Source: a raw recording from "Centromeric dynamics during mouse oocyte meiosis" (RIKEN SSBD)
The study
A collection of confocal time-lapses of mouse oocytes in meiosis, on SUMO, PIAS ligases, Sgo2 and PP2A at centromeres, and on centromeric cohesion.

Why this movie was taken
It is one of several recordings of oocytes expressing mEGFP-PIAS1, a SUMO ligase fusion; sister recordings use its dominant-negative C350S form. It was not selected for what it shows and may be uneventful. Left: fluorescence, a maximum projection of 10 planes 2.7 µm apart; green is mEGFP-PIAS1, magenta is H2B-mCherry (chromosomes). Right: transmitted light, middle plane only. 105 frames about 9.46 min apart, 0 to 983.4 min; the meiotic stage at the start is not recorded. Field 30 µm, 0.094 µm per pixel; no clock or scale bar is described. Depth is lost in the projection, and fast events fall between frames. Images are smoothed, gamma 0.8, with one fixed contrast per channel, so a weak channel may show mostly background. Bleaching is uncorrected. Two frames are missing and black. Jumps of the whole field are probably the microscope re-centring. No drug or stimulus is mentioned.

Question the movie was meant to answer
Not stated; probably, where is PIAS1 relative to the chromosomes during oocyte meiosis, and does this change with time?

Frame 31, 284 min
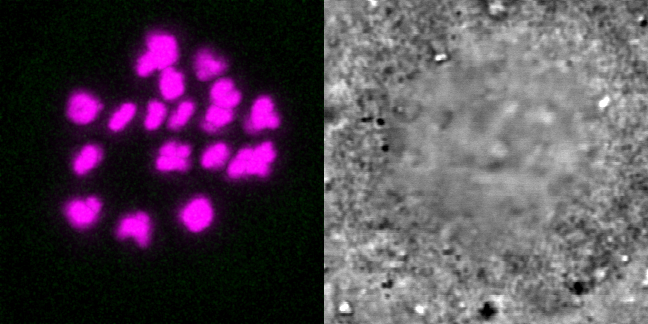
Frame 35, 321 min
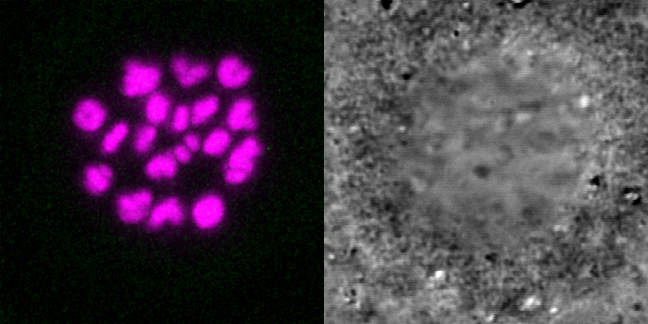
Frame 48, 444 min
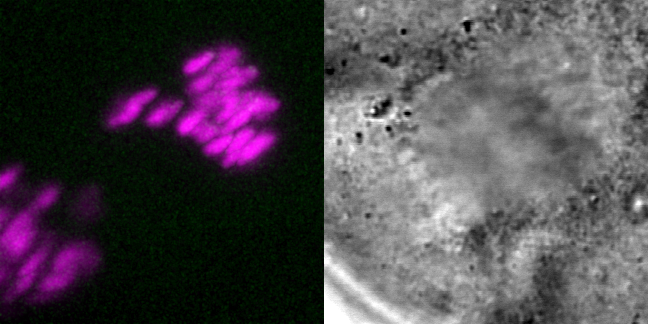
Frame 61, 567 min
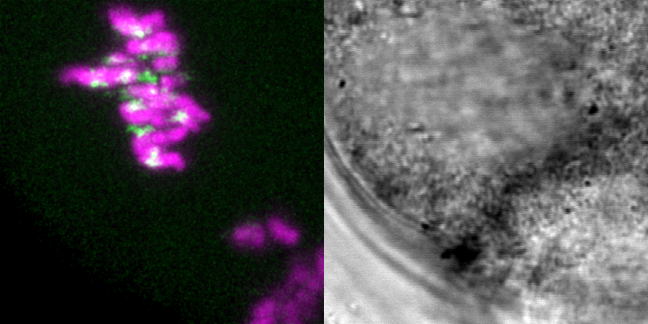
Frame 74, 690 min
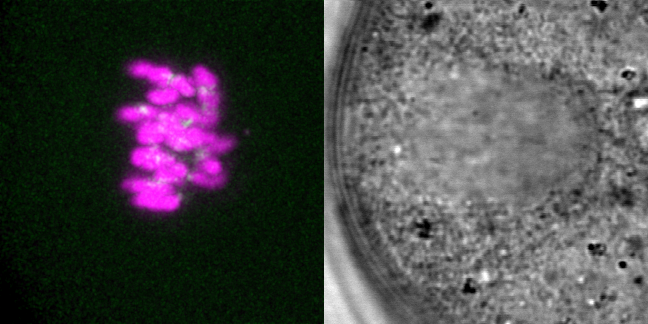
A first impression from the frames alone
A rounded H2B-free PIAS1 body about 3 µm across forms between the separated sets. mEGFP-PIAS1 appears as a thin line at 492 min and a round patch with no H2B at 501–511 min, then fades, with traces near the polar body boundary to about 577–586 min. A midzone disc first seen edge-on and then face-on would explain the change of shape, as would assembly of a condensate-like body. Worm PIAS protein moves to the midzone in anaphase, but a mammalian PIAS1 body here is not explained by the background. The notes record one in a sister oocyte too, which argues against a chance aggregate.

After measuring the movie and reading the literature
Tagged PIAS1 gathers where polar body pinches off
In both mouse egg cells that were seen to divide while making the normal tagged enzyme PIAS1, it gathered for under about two hours in a compact, DNA-free patch between the two separated chromosome groups, most likely the midbody; what draws it there was not tested.

The tests that would identify this body cannot be run on these files: there is no microtubule marker, z-stack, endogenous stain or mEGFP-only oocyte. What follows is a localisation of an overexpressed fusion in two oocytes.

The observation holds. This oocyte's chromosome sets are seen apart at 444 min. About 47 min later mEGFP-PIAS1 appears between them as a thin streak, then a round patch about 4 µm wide at half maximum, which flattens, shrinks and fades. It peaks at z 24-30, with nothing comparable beforehand. It is H2B-free in frames 53-56; afterwards the residue lies beside polar-body chromosomes, so the late trace is ambiguous.

The best reading is the spindle midzone becoming the midbody. It is present in 2 of 2 wild-type oocytes seen to divide. In the sister, L4, PIAS1 begins as a 6 µm band across the gap, thickens, and condenses over about an hour to a 2-3 µm remnant at the polar-body boundary visible in transmitted light. A chance aggregate would hardly repeat this place and stage. Onset is not identical, two frames after separation in L4 and five here. The projection could in principle superimpose an object from another depth; two orientations make that unlikely, not impossible. Disc rotation versus growth is unresolved.

The other two wild-type movies opened show no anaphase in the frames viewed. Two C350S oocytes did divide and showed no body, 0 of 2. Bodies of similar contrast added to those frames were found in every trial, but the bridge is near or outside the field for much of the window and the small late remnant was not simulated. C350S also has little chromosome signal here. So a need for ligase activity is a suggestion only, and I have lowered its probability.

The record is silent and the paper was not found; its authors may have noted this. The nearest paper I opened shows worm PIAS at the oocyte midzone, fading by late anaphase. What remains as new is a mammalian PIAS1 fusion that appears after separation and lasts to the polar-body boundary. Against a simple SUMO story, SUMO-2/3 was described only on chromosomes at mouse anaphase I. The midbody's ring and cap are known, and many proteins reach it, so this is a new case of a known kind.

Deciding test: endogenous PIAS1 and SUMO with tubulin and MKLP1 at telophase I, with mEGFP alone and expression-matched C350S. An equal mEGFP signal would make the finding ordinary.

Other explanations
1. Chance aggregate or condensate unrelated to the spindle (about 10%). For: rounded, overexpressed fusion. Against: same stage and place in 2 of 2, band-first in L4, none before anaphase.
2. Passive retention of any tagged protein in the dense bridge (about 10%). For: many proteins reach the oocyte midbody and there is no mEGFP-only control. Against: several-fold local excess; C350S carries the same tag and shows none in 2 of 2, with the coverage limit above. Not excluded.
3. Debris, autofluorescence or chromatin fragment (about 5%). Against: red at background in frames 53-56, appears and fades, recurs in L4. For: H2B lies beside the late remnant.
Projection artefact: a maximum projection could place an object from another depth between the sets; two different orientations and the L4 boundary argue against it, but depth is untested.
Separate question, C350S absence: trivial causes (bridge out of view, lower expression, two unlucky oocytes) are more likely than not, about 60%. C350S also has little chromosome signal in these frames (mean excess -4.3 to 10.9), so any loss is not specific to this site.

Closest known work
Nearest, opened: PMC5222697 (passages). C. elegans oocytes: endogenous GFP-tagged GEI-17/PIAS goes from the midbivalent to the spindle midzone and fades by late anaphase. Same: PIAS family, female meiosis, midzone. New here: mouse PIAS1, seen only after separation, lasting until the polar-body boundary has formed. In a fusion, 2 oocytes.
PMC11496499 (opened, passages): mouse anaphase I; Aurora B at midzone and chromosomes, SUMO-2/3 on chromosomes only. This counts against a local SUMO-2/3 role, though telophase is not described in the passages read.
PMC10654508 (opened, passages): mouse oocyte midbody with PRC1 discs, MKLP1 ring and cap in telophase I. Same place and stage; no PIAS or SUMO in the passages read.
Not opened, abstract openings only: PMC6679583 (sumoylation in worm oocyte anaphase); PMC4616058 (SENP3 on mouse oocyte spindles); PMC4652202, PMC10979585, PMC5171826 (Cep55, KIFC3, Kif2a at the oocyte midbody).

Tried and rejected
Bleed-through: red at background in frames 53-56. Pre-anaphase aggregate: no qualifying object in main frames 20-52. Ring: no central dip at frame 54; blur could hide one. L1 and L6 as controls: no anaphase in the frames viewed.
Detector hits not counted: small ones in C350S L27 frames 48 (two, near image edges, before separation) and 73, L26 frame 44, L1 frames 43 and 47, and L4 frame 54 at the image edge. The injection test used a larger area cut (200 px) than the scan (60 px) and random sites, so it does not test the small late remnant.

